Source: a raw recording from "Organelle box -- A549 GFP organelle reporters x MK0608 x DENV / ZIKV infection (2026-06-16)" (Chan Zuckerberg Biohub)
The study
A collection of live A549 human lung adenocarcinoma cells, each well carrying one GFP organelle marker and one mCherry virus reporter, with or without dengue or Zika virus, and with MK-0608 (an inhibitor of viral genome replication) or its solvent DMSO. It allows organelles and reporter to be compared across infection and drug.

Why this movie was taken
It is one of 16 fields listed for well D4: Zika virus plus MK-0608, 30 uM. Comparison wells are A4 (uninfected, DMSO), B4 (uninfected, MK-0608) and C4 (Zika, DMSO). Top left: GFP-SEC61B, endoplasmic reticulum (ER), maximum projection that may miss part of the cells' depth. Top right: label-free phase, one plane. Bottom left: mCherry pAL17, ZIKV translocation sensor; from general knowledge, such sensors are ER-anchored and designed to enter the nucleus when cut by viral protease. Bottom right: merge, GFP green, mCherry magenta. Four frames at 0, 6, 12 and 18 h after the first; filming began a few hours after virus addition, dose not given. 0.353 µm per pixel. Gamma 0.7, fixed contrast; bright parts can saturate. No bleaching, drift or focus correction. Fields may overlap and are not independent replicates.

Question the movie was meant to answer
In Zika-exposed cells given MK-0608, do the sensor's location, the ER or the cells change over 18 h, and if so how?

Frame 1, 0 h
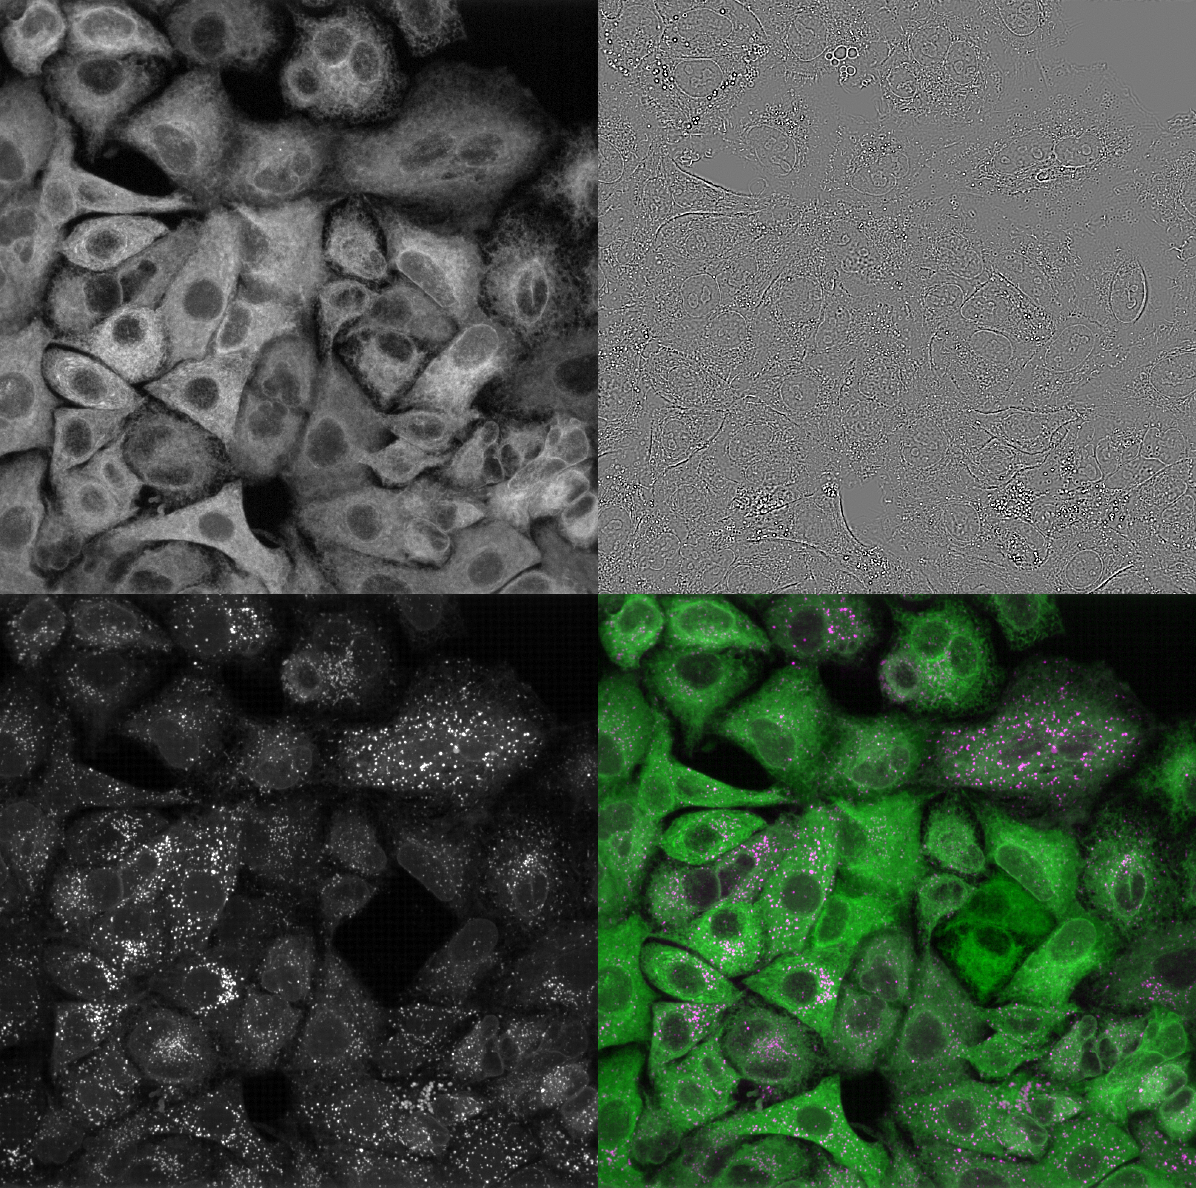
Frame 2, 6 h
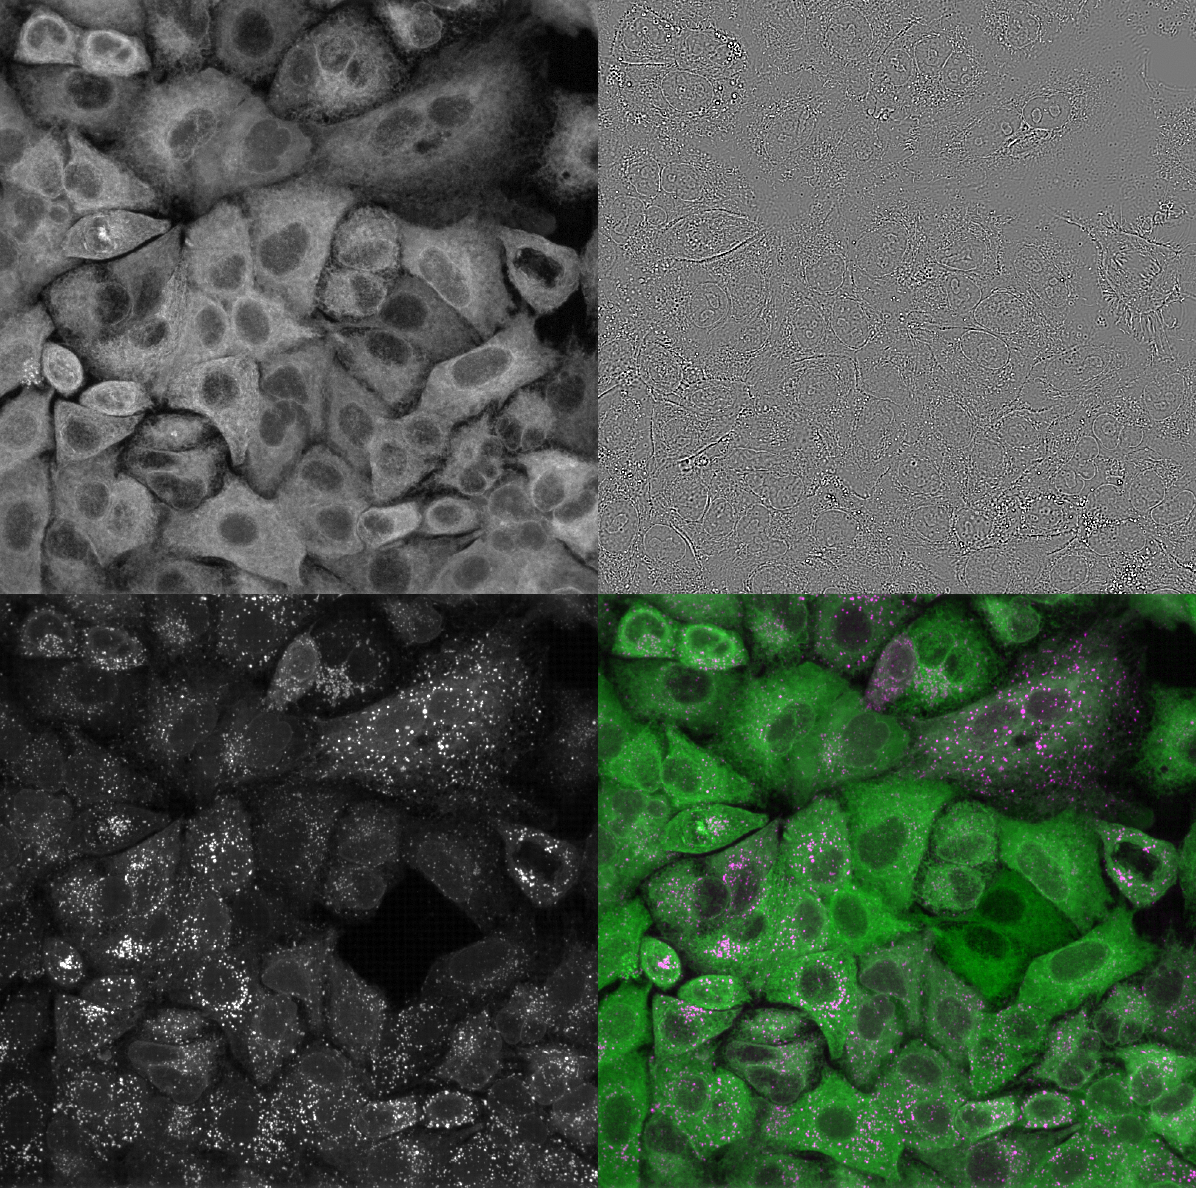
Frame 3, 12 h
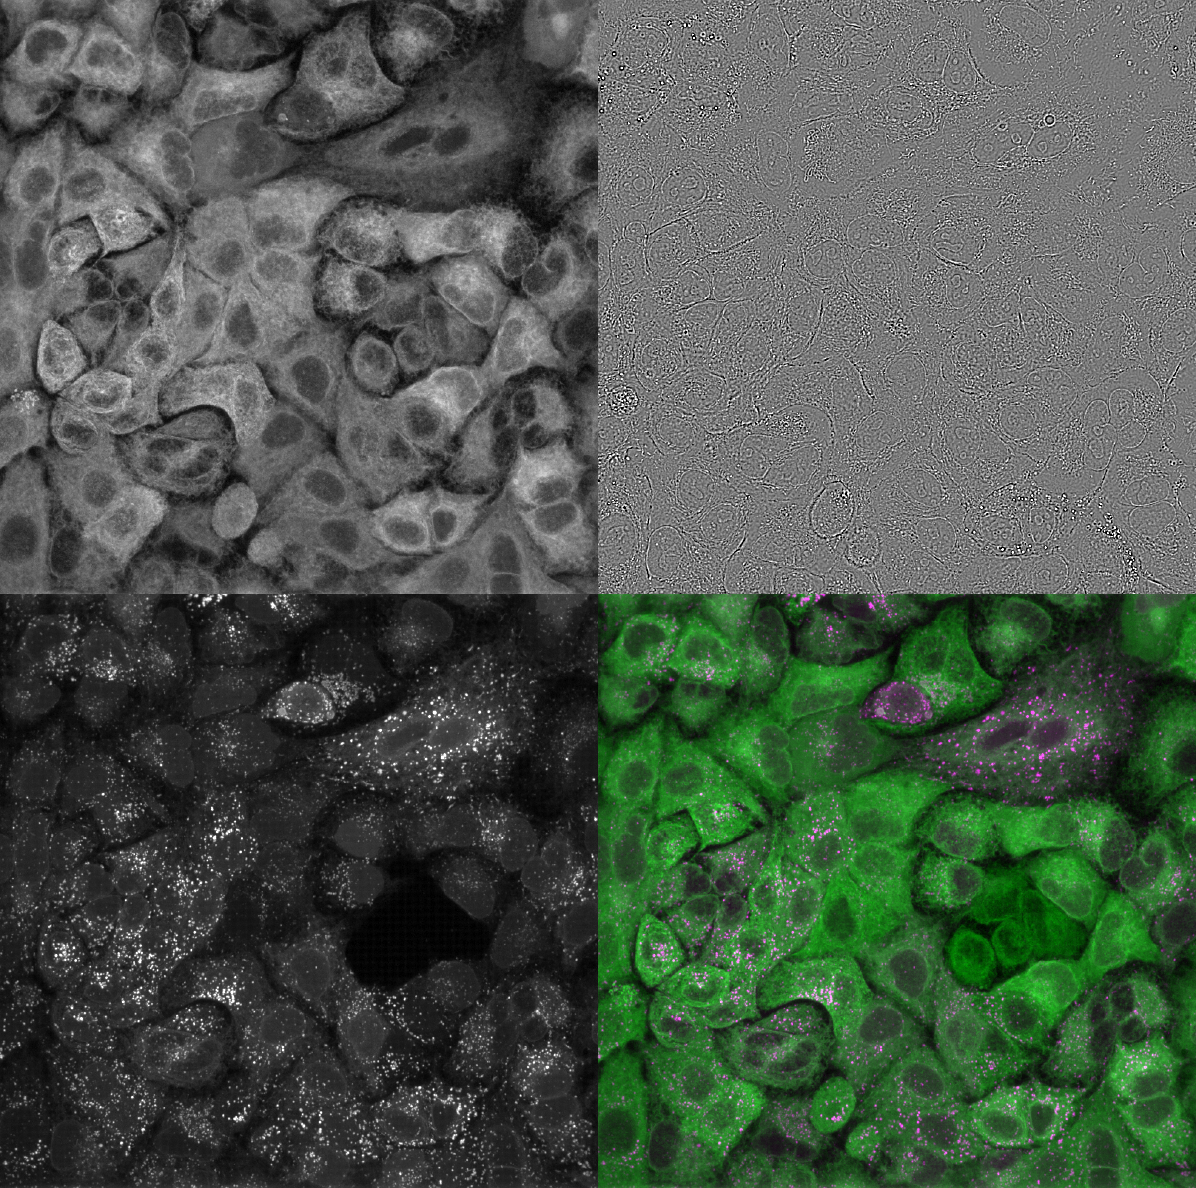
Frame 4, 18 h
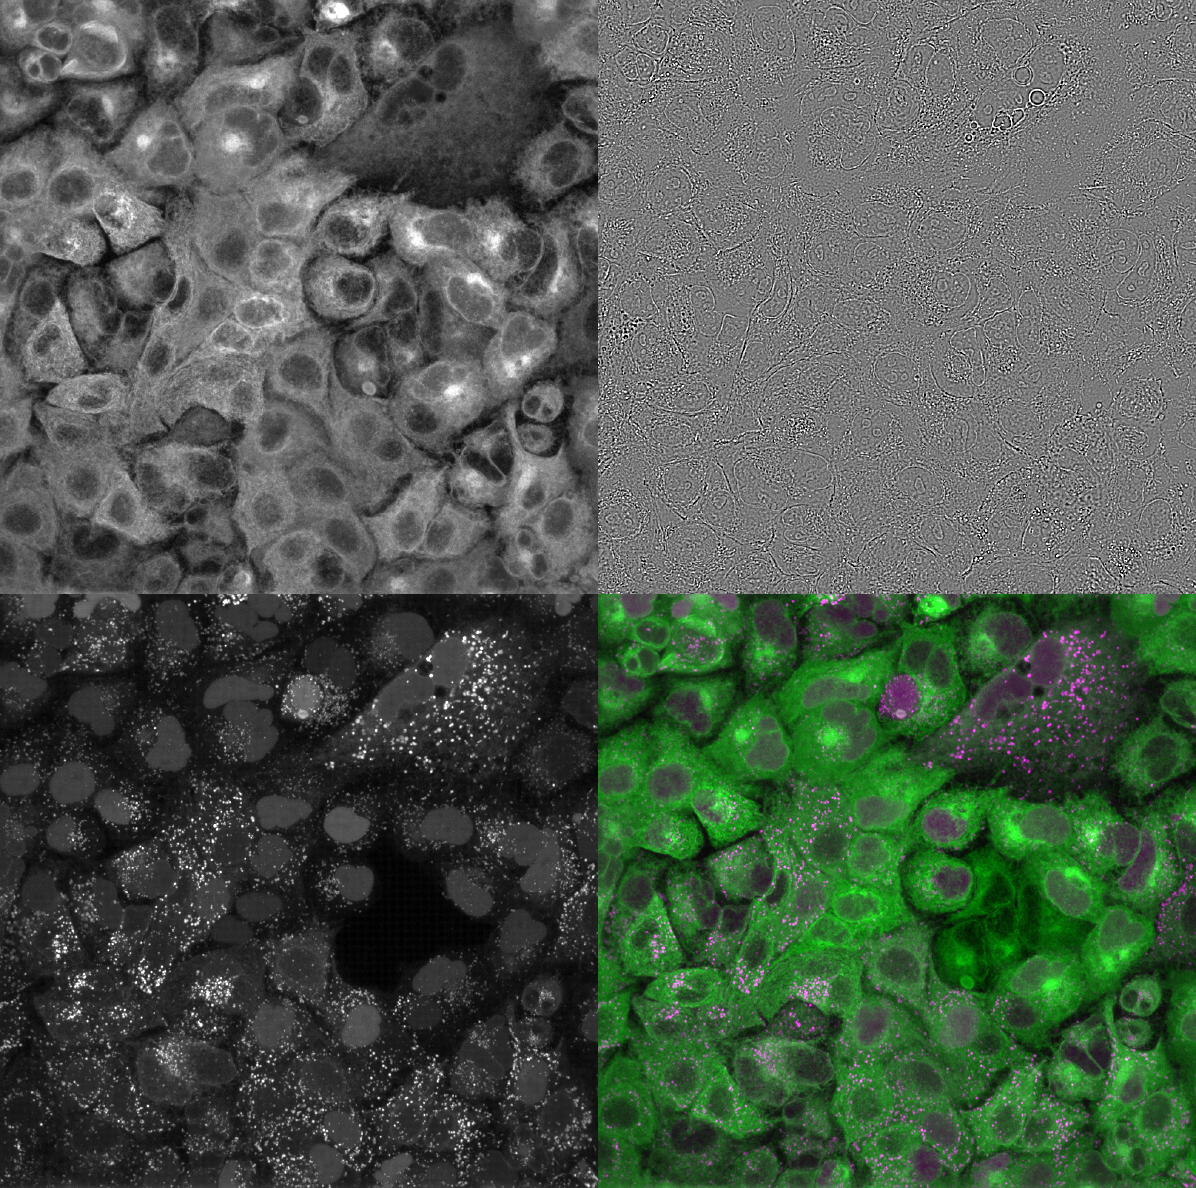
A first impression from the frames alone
Nuclear sensor release and ER masses are partly uncoupled between cells. Seen: some filled nuclei, including those of the binucleate cell, have no obvious SEC61B mass, while other cells have both. Inference: cleavage may need less viral protein than ER clustering. MK-0608 might widen this gap, because protein made from few RNA copies could cut sensor before enough replication membrane forms. Flat, large cells might also dilute or hide a mass, and the projection may miss depth.

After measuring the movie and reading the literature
Virus sensor signal without ER clumps, drug-independent
In Zika-exposed cells about one in four scored nuclei with released sensor had no visible clump of ER, and this was as common without the drug (18 of 76) as with it (13 of 51), so there is no sign that the drug causes the mismatch.

First, what could not be tested: infection age, viral protein and full depth are not in the data, there is one well per condition, and frames are 6 h apart. Any cause below is inferred.

The observation is real. At 18 h in the drug-treated Zika well, some cells have sensor in the nucleus but no bright ER mass. In the binucleate cell, nuclear sensor rises relative to the surrounding cytoplasm between 12 and 18 h (0.96 to 1.73 and 0.82 to 1.38) while the ER stays even. Its release is weak, within the spread of ratios in uninfected cells, so it is not a strong example alone. Of 23 hand-placed nuclei in the field, 10 lacked a mass, 4 were weak and 9 had one.

The reader proposed that MK-0608 widens the gap. I scored the ER around shuffled nuclei from three drug fields and two DMSO fields. No mass was seen in 13 of 51 drug and 18 of 76 DMSO nuclei, 25% against 24%. The interval, about -14 to +17 points, excludes only a large effect. Counting weak masses as none gives 23 of 51 against 26 of 76, leaning toward the drug but not significant (p=0.27). An apparent loss of correlation between release and ER peak in drug fields disappears once nuclei are matched for degree of release.

The mismatch therefore belongs to Zika exposure here, with or without inhibitor. A delay is plausible: four mass-bearing DMSO cells measured at 6 h were already releasing, and I have no clear case of a mass first. Yet of 12 DMSO nuclei without a mass at 12 h, 6 still seemed to lack one at 18 h, 1 gained one and 5 were lost, so a short fixed lag is not enough. Sensor abundance may help: in drug fields no-mass nuclei are brighter at equal contrast, but in DMSO they are not.

The maximum projection may miss a mass in some cells, and flat cells may spread it thin. Reduced size and fixed display do not easily explain presence in one cell and absence beside it, and both arms share them.

No paper accompanies the record. The nearest opened study already describes Zika-infected cells with normal ER beside cells with large ER compartments (PMC10754076). A dengue study using a cleaved nuclear reporter with an ER marker reports that both rise together (PMC9640912). What is new is only the side-by-side count under MK-0608, and it shows no detectable difference.

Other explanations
1. MK-0608 widens the gap (first reader): about 12%. Against: 25% v 24% without mass; contrast bands 2.5-4: 6/26 v 9/20; 4-6: 5/19 v 5/26; 6-9: 2/6 v 4/30, none significant (p=0.20, 0.72, 0.26). For: the two upper bands and the weak-as-none count lean its way; automatic ER peak is below 2.6 in 59% of D4 v 43% (C4 18 h) and 37% (C4 12 h) of nuclei at contrast 2.5-6, though that score is contaminated. An effect up to about 17 points is not excluded.

2. Plain time lag, release first and mass later: about 35%, overlapping with the main explanation. For: the binucleate cell released between 12 and 18 h; four mass-bearing C4 cells measured at 6 h all already had nuclear contrast 2.7-9.0, so I have no clear case of a mass before release. Against: 6 of 12 C4 nuclei apparently stay without a mass for 6 h. Hourly tracking cannot be run.

3. Cleavage needs less viral protein than clustering (first half of the reader's inference): compatible, untested; needs NS3/NS4B staining.

4. Projection or flat cells hide a mass: about 20% as main cause; several no-mass cells are flat. Cannot be tested without the stack.

5. Other artefact (drift, display, neighbour assignment): about 3%. The percentages overlap.

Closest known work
PMC10754076 (opened, passages read), the nearest: Zika-infected HeLa cells divide into those with main perinuclear ER compartments, those with several small clusters and those with normal ER; over 80% have main compartments at 32 h, and NS1-4B alone clusters ER. Same: mass phenotype and infected cells without it. Different: no cleavage sensor, no MK-0608. What is left as new: only that the mismatch is scored against a live sensor, in A549, with and without MK-0608.

PMC9640912 (opened, passages read): cleaved nuclear reporter plus ER marker in live DENV-infected U2OS cells; nuclear signal and perinuclear ER intensity strongly correlated, n=14 cells. Different: DENV, no drug in the passages read, coupling rather than exceptions.

PMC6508626 (not opened, abstract opening): separates DENV RNA replication from organelle formation genetically.

PMC4862633 (not opened, abstract opening): 7DMA (MK-0608) inhibits Zika replication.

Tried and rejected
First segmentation merged nuclei with puncta and counted unfilled cells; replaced by a multi-threshold one, which still misses nuclei including the binucleate pair. The automatic ER peak is inflated by gaps and neighbours: 3 of 16 uninfected B4_6 nuclei exceed 2.3, so it was not used to call a mass. Presence of a mass was scored by eye on shuffled crops; I had seen the wells first, so blinding is imperfect and there was one scorer. Dropped: my earlier statement that the order of events is not fixed, because measured mass-bearing C4 cells at 6 h were already filled. Dropped: a drug-specific loss of correlation, because it vanishes at matched contrast. A check gave no output. A4 was not opened.

